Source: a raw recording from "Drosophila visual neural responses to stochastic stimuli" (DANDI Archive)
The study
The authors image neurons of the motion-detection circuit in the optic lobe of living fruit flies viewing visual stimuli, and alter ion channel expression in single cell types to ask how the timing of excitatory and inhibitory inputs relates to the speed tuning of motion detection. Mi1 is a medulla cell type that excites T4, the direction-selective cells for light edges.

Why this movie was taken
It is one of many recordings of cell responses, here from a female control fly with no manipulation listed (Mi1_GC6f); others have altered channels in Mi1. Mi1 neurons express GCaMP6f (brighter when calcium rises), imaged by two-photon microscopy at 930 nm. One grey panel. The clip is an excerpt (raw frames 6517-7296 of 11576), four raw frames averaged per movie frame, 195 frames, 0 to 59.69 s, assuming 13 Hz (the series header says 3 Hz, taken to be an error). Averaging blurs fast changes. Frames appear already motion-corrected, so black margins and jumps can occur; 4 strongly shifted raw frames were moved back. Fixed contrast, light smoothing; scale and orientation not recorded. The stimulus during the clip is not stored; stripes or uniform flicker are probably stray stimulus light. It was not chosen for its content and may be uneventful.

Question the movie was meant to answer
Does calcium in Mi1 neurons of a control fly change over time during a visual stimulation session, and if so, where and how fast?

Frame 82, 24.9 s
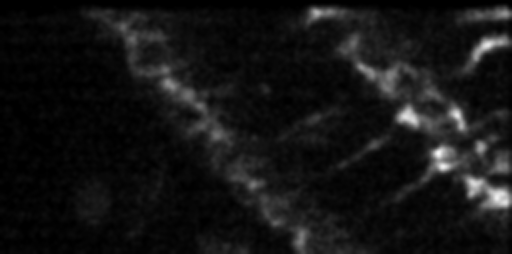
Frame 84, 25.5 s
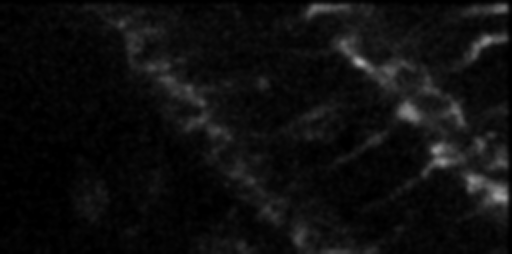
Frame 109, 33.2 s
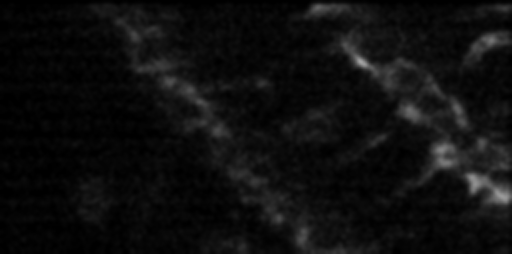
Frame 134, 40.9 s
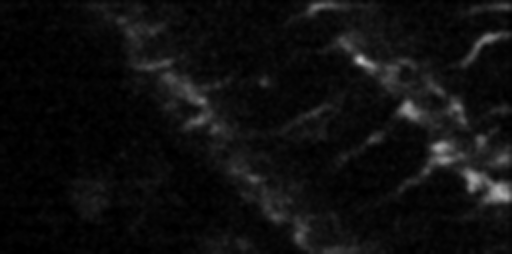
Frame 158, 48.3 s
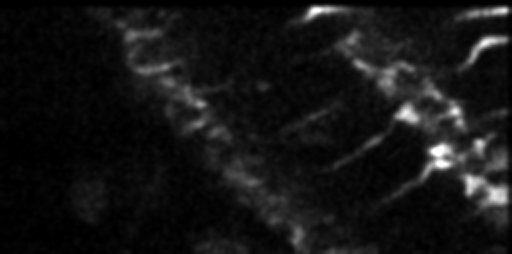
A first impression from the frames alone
One Mi1 arbor takes up a seconds-long, display-saturating calcium load while its neighbours stay low or rise only briefly. Seen: from 34.8 to 35.4 s the inner and outer swellings more than double and saturate. A third lobe at the edge also saturates (35.7 s). The signal has a second hump near 37.5 s and returns only by about 39.4 s, and the arbor outlines nearby hold. The same three lobes light together at 3.4 s. Shared rises elsewhere mostly last under a second. Inference: this is sustained or repeated calcium entry in one cell, so either its column got local, long-lasting light drive or the cell is unusually excitable (for example a plateau potential, or damage at the edge). A plateau in a normally graded Mi1 cell of a control fly would matter, because these flies are the baseline for channel manipulations.

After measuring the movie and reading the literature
A seconds-long calcium rise in one Mi1 arbor
One nerve-cell arbor at the edge of a fly's visual centre brightened for about three seconds while its surroundings did not, and because similar isolated long rises appear in two of five other recordings, both from normal flies, it need not be an abnormal cell, though its cause is untested.

The cause of this event is untested: the stimulus is not stored, so neither alignment to light nor a dark control can be run. What can be settled is whether it is real and whether it marks this cell as unusual.

It is real. Mi1 cells signal light increments, about one per visual column, and most tissue here brightens in short shared transients. One arbor at the right edge rises from 34.8 s, peaks at 35.7 s at no less than 3.6-5.8 times its resting level, and is still at 2.8-3.1 times at 36.6-37.2 s while nearby regions are near baseline. It is the 1 event in this movie that stays isolated from its surroundings for at least 2.5 s (3.4 s). A spot that collapses in real focus jumps is steady, and the outline does not move. The lobes share private fluctuations, suggesting one cell, but overlapping cells are not excluded.

Could processing make it? Averaging four raw frames blurs time by 0.31 s and cannot create a 3.4 s event. Clipping hides the true peak. The fixed excerpt covers 780 of 11576 raw frames, so how often the arbor does this is unknown. Stored motion correction and cropping at the edge are the weakest point, but they do not explain a stable outline.

Is the cell unusual? The same strict test finds isolated runs in 2 of 5 other movies, both control flies: 3 events in one and 1 in another, one V-shaped arbor doing it twice. The same fly's second clip gives only margin hits, and the para-RNAi and Shaker-DN clips give none. So long local rises occur in 3 of 4 control clips including this one, which removes the reason to call this cell abnormal. It does not disprove a plateau mechanism, and two manipulated clips cannot support a channel effect. Against my reading, regression on the shared signal found comparable runs only here and in the Shaker-DN clip, and a broader group rise, not single arbors, makes up the largest events in one control.

The decay is slower than after the arbor's other two rises under any assumed floor (about 1.8-2.7 s against under 1 s), so input probably persisted. The nearest opened paper shows Mi1 calcium holding a plateau during maintained light (PMC13211874), and Mi1 responses are spatially local (PMC8891015). Local visual drive is therefore the simplest account (about 60%), with light-independent local activity next.

The source paper could not be opened. What remains is a modest, real example: control Mi1 recordings contain seconds-long, arbor-specific rises.

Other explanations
1. Spontaneous or network-driven local activity, independent of light: about 22%. For: same appearance; sequential group rises in rec_15983269. Against: nothing; not separable without the stimulus.
2. Intrinsic plateau or hyperexcitability of this one cell: about 10%. For: rise over 2-3 frames, slow decay, single occurrence, edge position. Against: isolated long rises in 2 of 5 other movies, in undisturbed control flies. Recurrence elsewhere does not exclude a plateau mechanism; it only removes the reason to call this cell unusual.
3. Two or more overlapping cells driven together: possible and not excluded, compatible with any of the above (third lobe is at the edge).
4. Damage or overload: about 3%. Against: return to 0.85-0.91 at 42.2-42.8 s, shared transients afterwards.
5. Motion, focus, registration or display: about 5%. Against: a check focus spot, a check outline; clipping hides the peak but unclipped shoulders and the thin process show the rise.

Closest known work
Nearest opened: PMC13211874. Mi1 GCaMP6f responds to full-field flashes with a transient, then a sustained plateau until light-off. Same: cell type, indicator, sustained calcium. Differs: known full-field stimulus, averaged axon terminals. What is left here is only that single arbors show isolated seconds-long rises under an unknown stimulus; no mechanism is new.
PMC10256145 (opened in part): Mi1 GCaMP6f to 1 s local 5-degree steps; models the indicator as a 200 ms filter. Differs: averaged, short steps.
PMC8891015 (opened in part): Mi1 membrane voltage under pixel white noise, positively correlated with luminance. Differs: voltage; no plateau events in passages read.
PMC12672718 (opened in part): simulation that groups Mi1 with transient cells; a contrast to seconds-long rises, but under step light, not this stimulus.

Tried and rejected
Focus or position artefact: not supported. Saturation as cause: rejected. Sensor decay alone: disfavoured. The first tau (1.7 s) is not trustworthy because its floor hit the fit limit; with fixed floors of 0.9, 1.2 and 1.5, tau is 2.7, 2.2 and 1.8 s here, against 0.91, 0.59 and 0.38 s and 0.80, 0.32 and 0.05 s after the arbor's other two rises (the last value is at the fit limit; few points each, and clipping affects the peak).
Stimulus sequence shared between sessions: overlapping raw frames of this clip and the para-RNAi clip correlate only -0.16 to 0.12, so this gave no test.
Looser counts of 'repeats' (8 to 35 runs per movie) include shared rises, motion and margins and were replaced by a check. An earlier statement that 3 of 5 movies clearly repeat it, and that rises recur every 8-10 s, was too strong and is withdrawn.

